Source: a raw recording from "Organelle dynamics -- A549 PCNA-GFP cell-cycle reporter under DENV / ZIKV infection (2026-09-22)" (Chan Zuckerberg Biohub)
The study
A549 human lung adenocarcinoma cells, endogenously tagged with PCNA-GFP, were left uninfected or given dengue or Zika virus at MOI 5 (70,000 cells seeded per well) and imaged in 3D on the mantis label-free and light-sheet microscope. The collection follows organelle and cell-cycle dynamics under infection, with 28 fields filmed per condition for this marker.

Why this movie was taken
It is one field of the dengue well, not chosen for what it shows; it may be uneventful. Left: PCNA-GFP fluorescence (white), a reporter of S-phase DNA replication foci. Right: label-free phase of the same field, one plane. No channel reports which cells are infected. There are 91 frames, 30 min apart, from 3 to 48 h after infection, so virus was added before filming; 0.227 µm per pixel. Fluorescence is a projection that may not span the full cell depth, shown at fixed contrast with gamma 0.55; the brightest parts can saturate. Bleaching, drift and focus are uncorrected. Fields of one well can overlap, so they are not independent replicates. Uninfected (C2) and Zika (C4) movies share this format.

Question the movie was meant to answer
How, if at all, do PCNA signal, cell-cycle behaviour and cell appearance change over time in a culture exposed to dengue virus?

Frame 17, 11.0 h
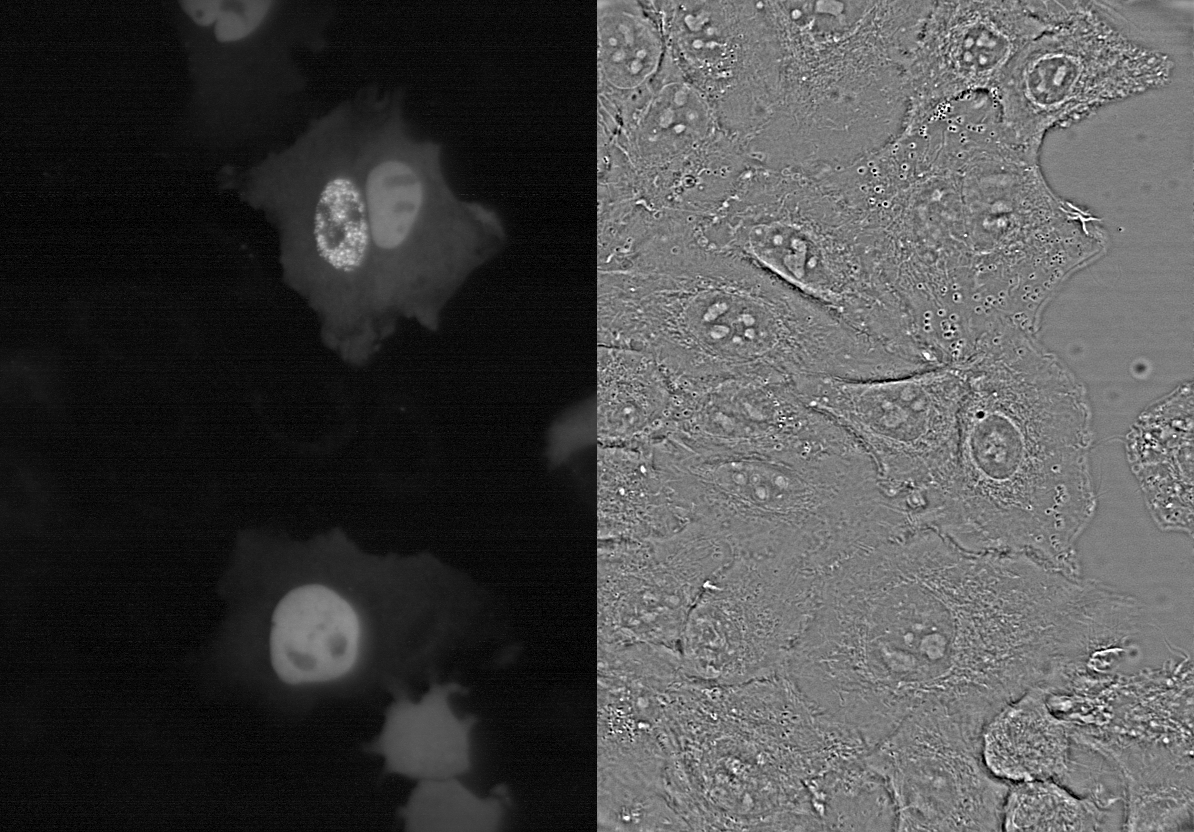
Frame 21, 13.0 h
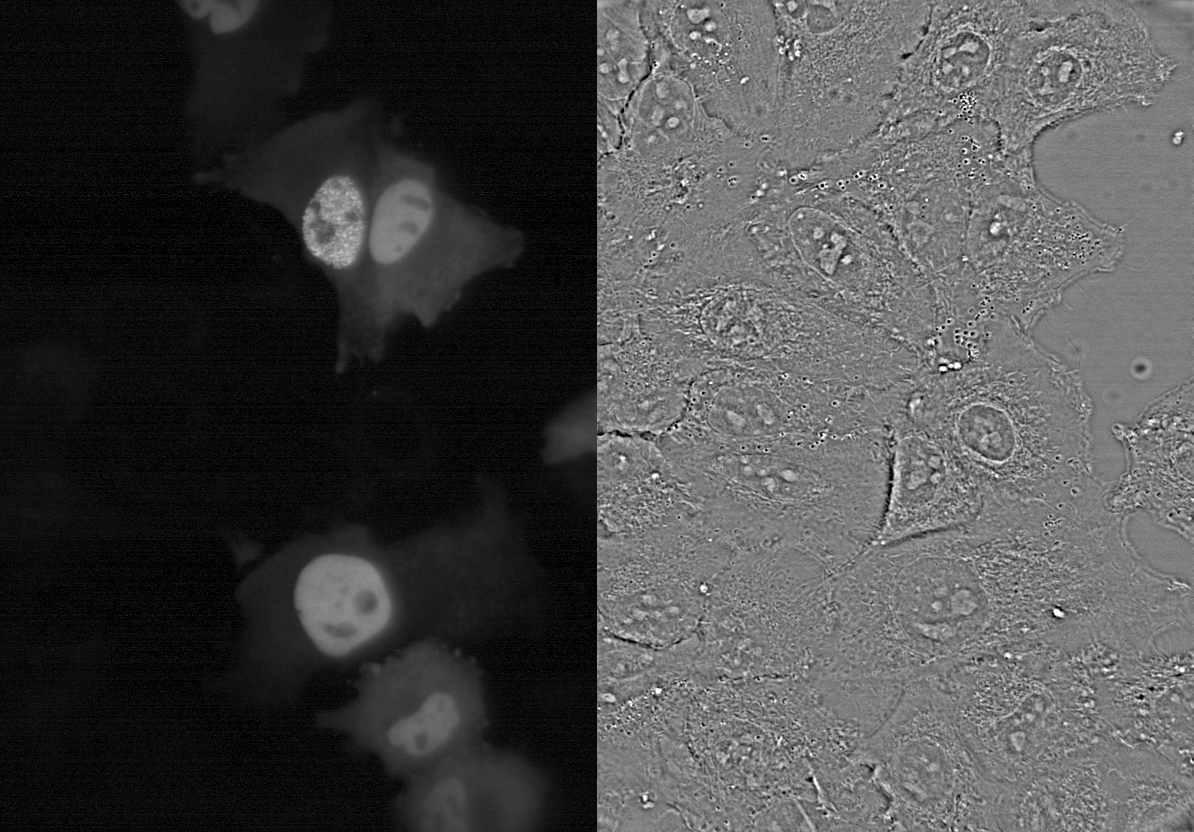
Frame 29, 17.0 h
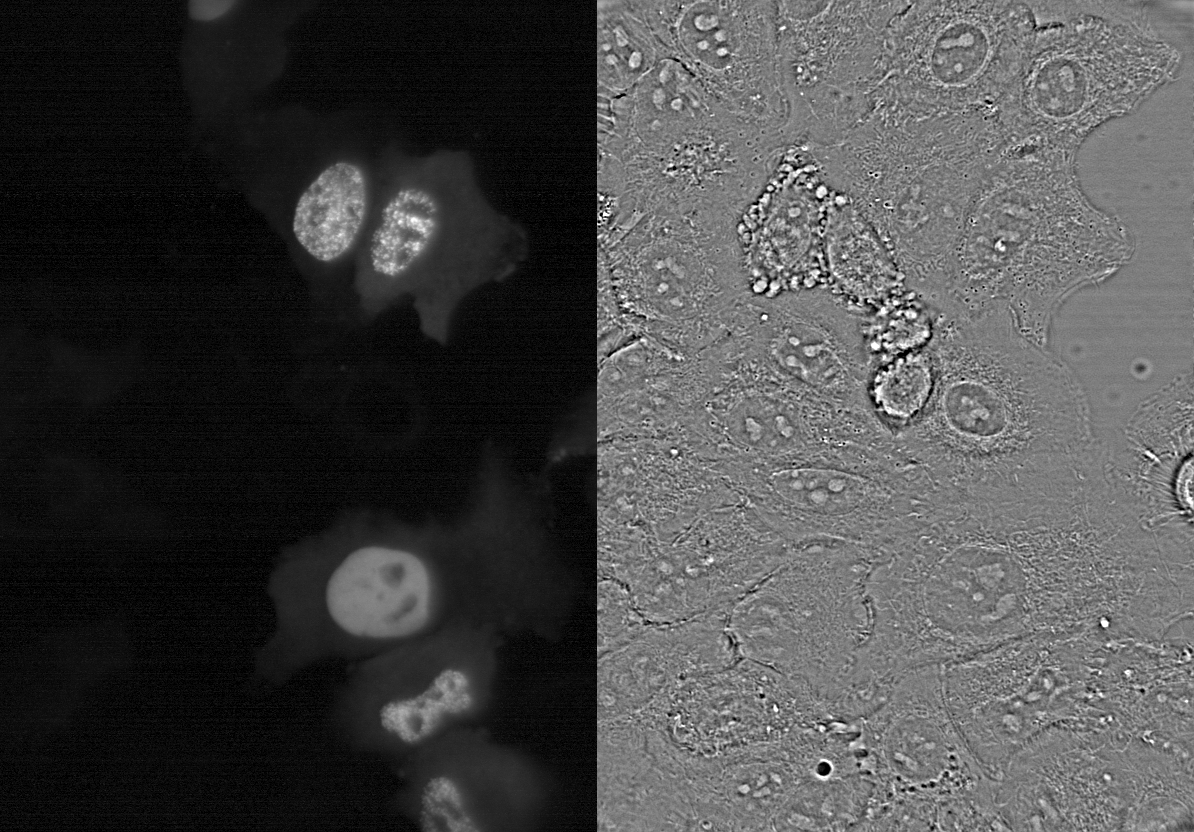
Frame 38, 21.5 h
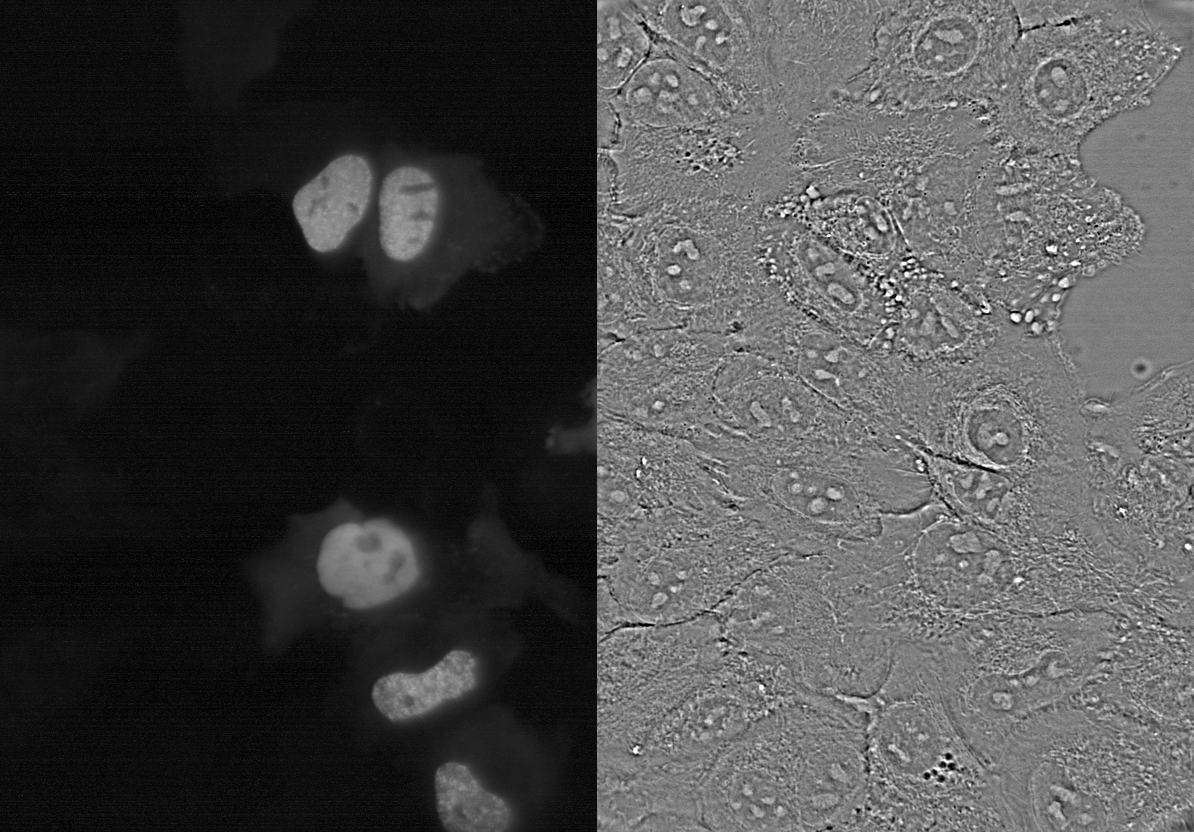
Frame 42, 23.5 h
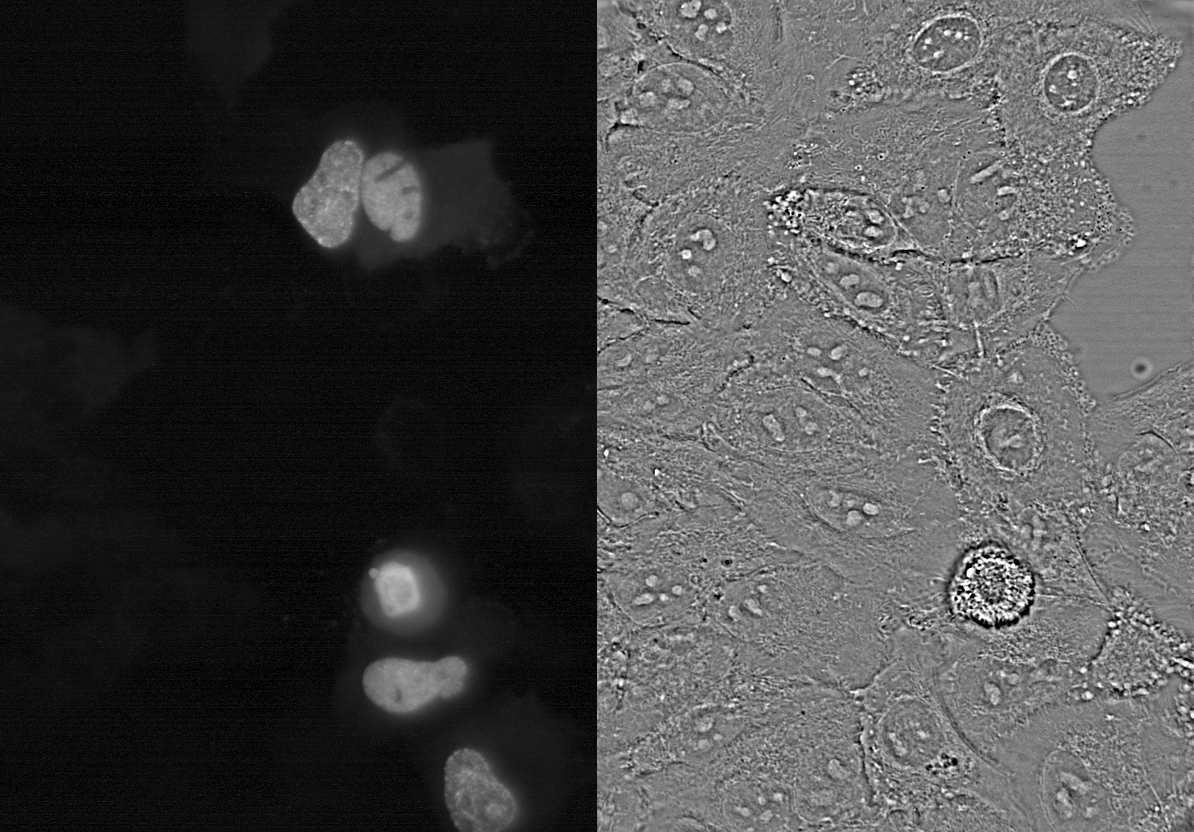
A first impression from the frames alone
S phase of about 17 h with a mid-phase fading and return of foci, then about 11 h without mitosis, then death. Frames: foci appear by 10 h, thin to faint granules around 19.5-22 h, become clear and partly peripheral again at 23.5-24.5 h, and are gone by 27.5 h. The nucleus then stays smooth until the cell collapses at 39 h. Known: PCNA foci mark loaded clamps, and the HeLa average S phase cited in the notes is 7.2 h. Inference: replication may have slowed in mid S and resumed for late domains, followed by G2 checkpoint arrest. Virus, light damage or pre-existing replication stress could each cause it. The dip makes it more than a uniformly slow S phase, but a projection of limited depth could create part of it.

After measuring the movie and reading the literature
Dengue-well nuclei lack the normal late replication pattern
A cell in a dengue-exposed culture copied its DNA for a near-normal 17 hours, but its replication spots faded midway, came back weakly and never formed the large bright clusters that end replication in uninfected cells; it then died without dividing.

Tests first: infection of these cells, DNA synthesis, checkpoint state and full nuclear depth were not recorded, and only one dengue well exists here. What follows is about PCNA appearance in projections.

The described sequence is real. In the left nucleus foci appear at 10.0 h, stay strong to 19 h, fade from 19.5 h to near baseline at 23.0 h, return weakly at 23.5 h and are gone by 27.5 h. The nucleus stays smooth, does not divide, and collapses near 39 h.

Its meaning changes with controls. Fourteen uninfected nuclei in three fields had S phases of 13.5-17.5 h, median 15.25 h, so 17 h is ordinary. Failure to divide is not specific either: one uninfected nucleus remained undivided for over 30 h after S phase.

Two features lie outside all 14 controls. Mid-S texture falls to 0.08, where no control went below 0.122. And the end peak is 0.124, against 0.244-0.399 for uninfected nuclei, which finish with large bright clusters.

The weak ending is the stronger result. It is seen in 5 of 5 clearly scorable nuclei that entered S during filming in two dengue fields. A sixth, at the image edge, is ambiguous and strengthens around 23-24.5 h. Three of the five fade without a sharp end, so they may be stalled rather than finished. Three of three dengue-well nuclei already in S at 3 h show the late rise, so this well's optics can show it. One late-starting dengue run (0.280, from 44 h) was left out as a collapsing cell without close inspection. One Zika nucleus shows a normal late pattern, but other Zika runs were unresolved; no claim about Zika is made.

The dip-and-return is 1 nucleus. It is not field-wide: neighbours did not change at frame 42, and background steps fall elsewhere. But the neighbour also fell at frame 34, the steps are abrupt, and limited projection depth with tilt could have produced it. I put a mainly biological dip at 45%.

The best explanation, inferred at about 50%, is that replication started in virus-exposed, stressed cells declines before its normal late stage. Cause, mechanism and link to death are untested. Nuclei share one well and may be sisters; scoring was neither blind nor pre-set.

The record has no paper. I opened no literature paper. From its abstract opening, the nearest is S-phase arrest by an RNA virus (PMC9937006); dengue capsid-histone binding (PMC3164731) is a possible route. Blind scoring of all 28 dengue and 28 control fields in full depth, with EdU and viral antigen, would decide.

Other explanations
1. Abnormally long S phase (first reader's headline): not supported. 14 uninfected nuclei took 13.5-17.5 h. Under 5%.

2. Vertical shift, tilt, thickness or limited projection depth: could produce part or most of the dip, about 40%. For: one-frame steps, repeated fluctuation at 25.5-26.5 h, neighbour falling at frame 34. Against: neighbours unchanged at frame 42, nucleoli visible throughout, and 14 controls with the same projection never below 0.122. It could also lower late contrast in thickened or lobed dengue nuclei; about 20% as the main cause of the weak ending.

3. Normal early/mid/late switching: controls do have a shallow mid-S minimum and rim foci, but not this depth or weak end. About 10%.

4. Dengue-induced G2 arrest: 11.5 h without mitosis is seen, but an uninfected nucleus left S near 14.5 h and stayed undivided to 48 h. Not specific; no checkpoint marker.

5. Light damage, well or cell-health effect unrelated to virus: uninfected cells under nominally the same imaging finish S and divide, but a single dengue well cannot separate virus from well. About 20%.

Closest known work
No literature paper was opened; only the dataset record was. All below are known from search titles and abstract openings, so the novelty statement is weak.
- PMC9937006 (not opened), nearest: the RNA virus IBV, a coronavirus, interacts with DNA polymerase delta and induces damage response and S-phase arrest. Same kind of effect; different virus.
- PMC3447815 (not opened): live endogenous-PCNA imaging dividing S into early, mid and late patterns. Same readout; no virus.
- PMC9093132 (not opened): Zika in neural progenitors, mitotic entry with DNA damage. Related virus; different outcome and cells.
- PMC3164731 (not opened): dengue capsid binds core histones and inhibits nucleosome formation. Possible route only.
- PMC10653888 (not opened): stress response in dengue and Zika, translation arrest only with DENV4. Possible route only; serotype here unknown.
- PMC3966871 (not opened): proteome of dengue-2-infected A549. Same cell line; bulk data.
What may be left as new: live, single-cell loss of the late-S PCNA pattern in a dengue-exposed well.

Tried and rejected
- First tracking script returned nothing; rerun.
- The CV-threshold detection of S gave false or truncated runs for dying, edge-cut, merged or raised-baseline nuclei (e.g. 26.5 h in C2_0140, 43.5 h in Zika). In dengue, runs from collapsing cells or unclear tracks were also left out: main (433,147) late 0.145; 0155 (408,548) 0.130, (501,403) 0.280, (116,518) 0.122, (53,549) 0.130, (208,294) 0.131. The value 0.280 would contradict the claim if that run were true S phase; it starts at 44 h, when that cell looks to be collapsing, but I did not inspect it closely.
- Zika runs with low end values, (416,202) 0.132 and (286,166) 0.122, and others with high values, (100,205) 0.292 and (536,147) 0.384, were not resolved. So Zika sparing is not established.
- The Zika nucleus with the normal late pattern rounded up and later appeared fragmented, so a normal late pattern does not guarantee survival.
- Background or illumination steps as cause of the dip: frames do not match.
- Post-S arrest as dengue-specific: weakened by an undivided uninfected nucleus.
- Nucleolar contrast and edge sharpness did not separate nuclear depth from foci.

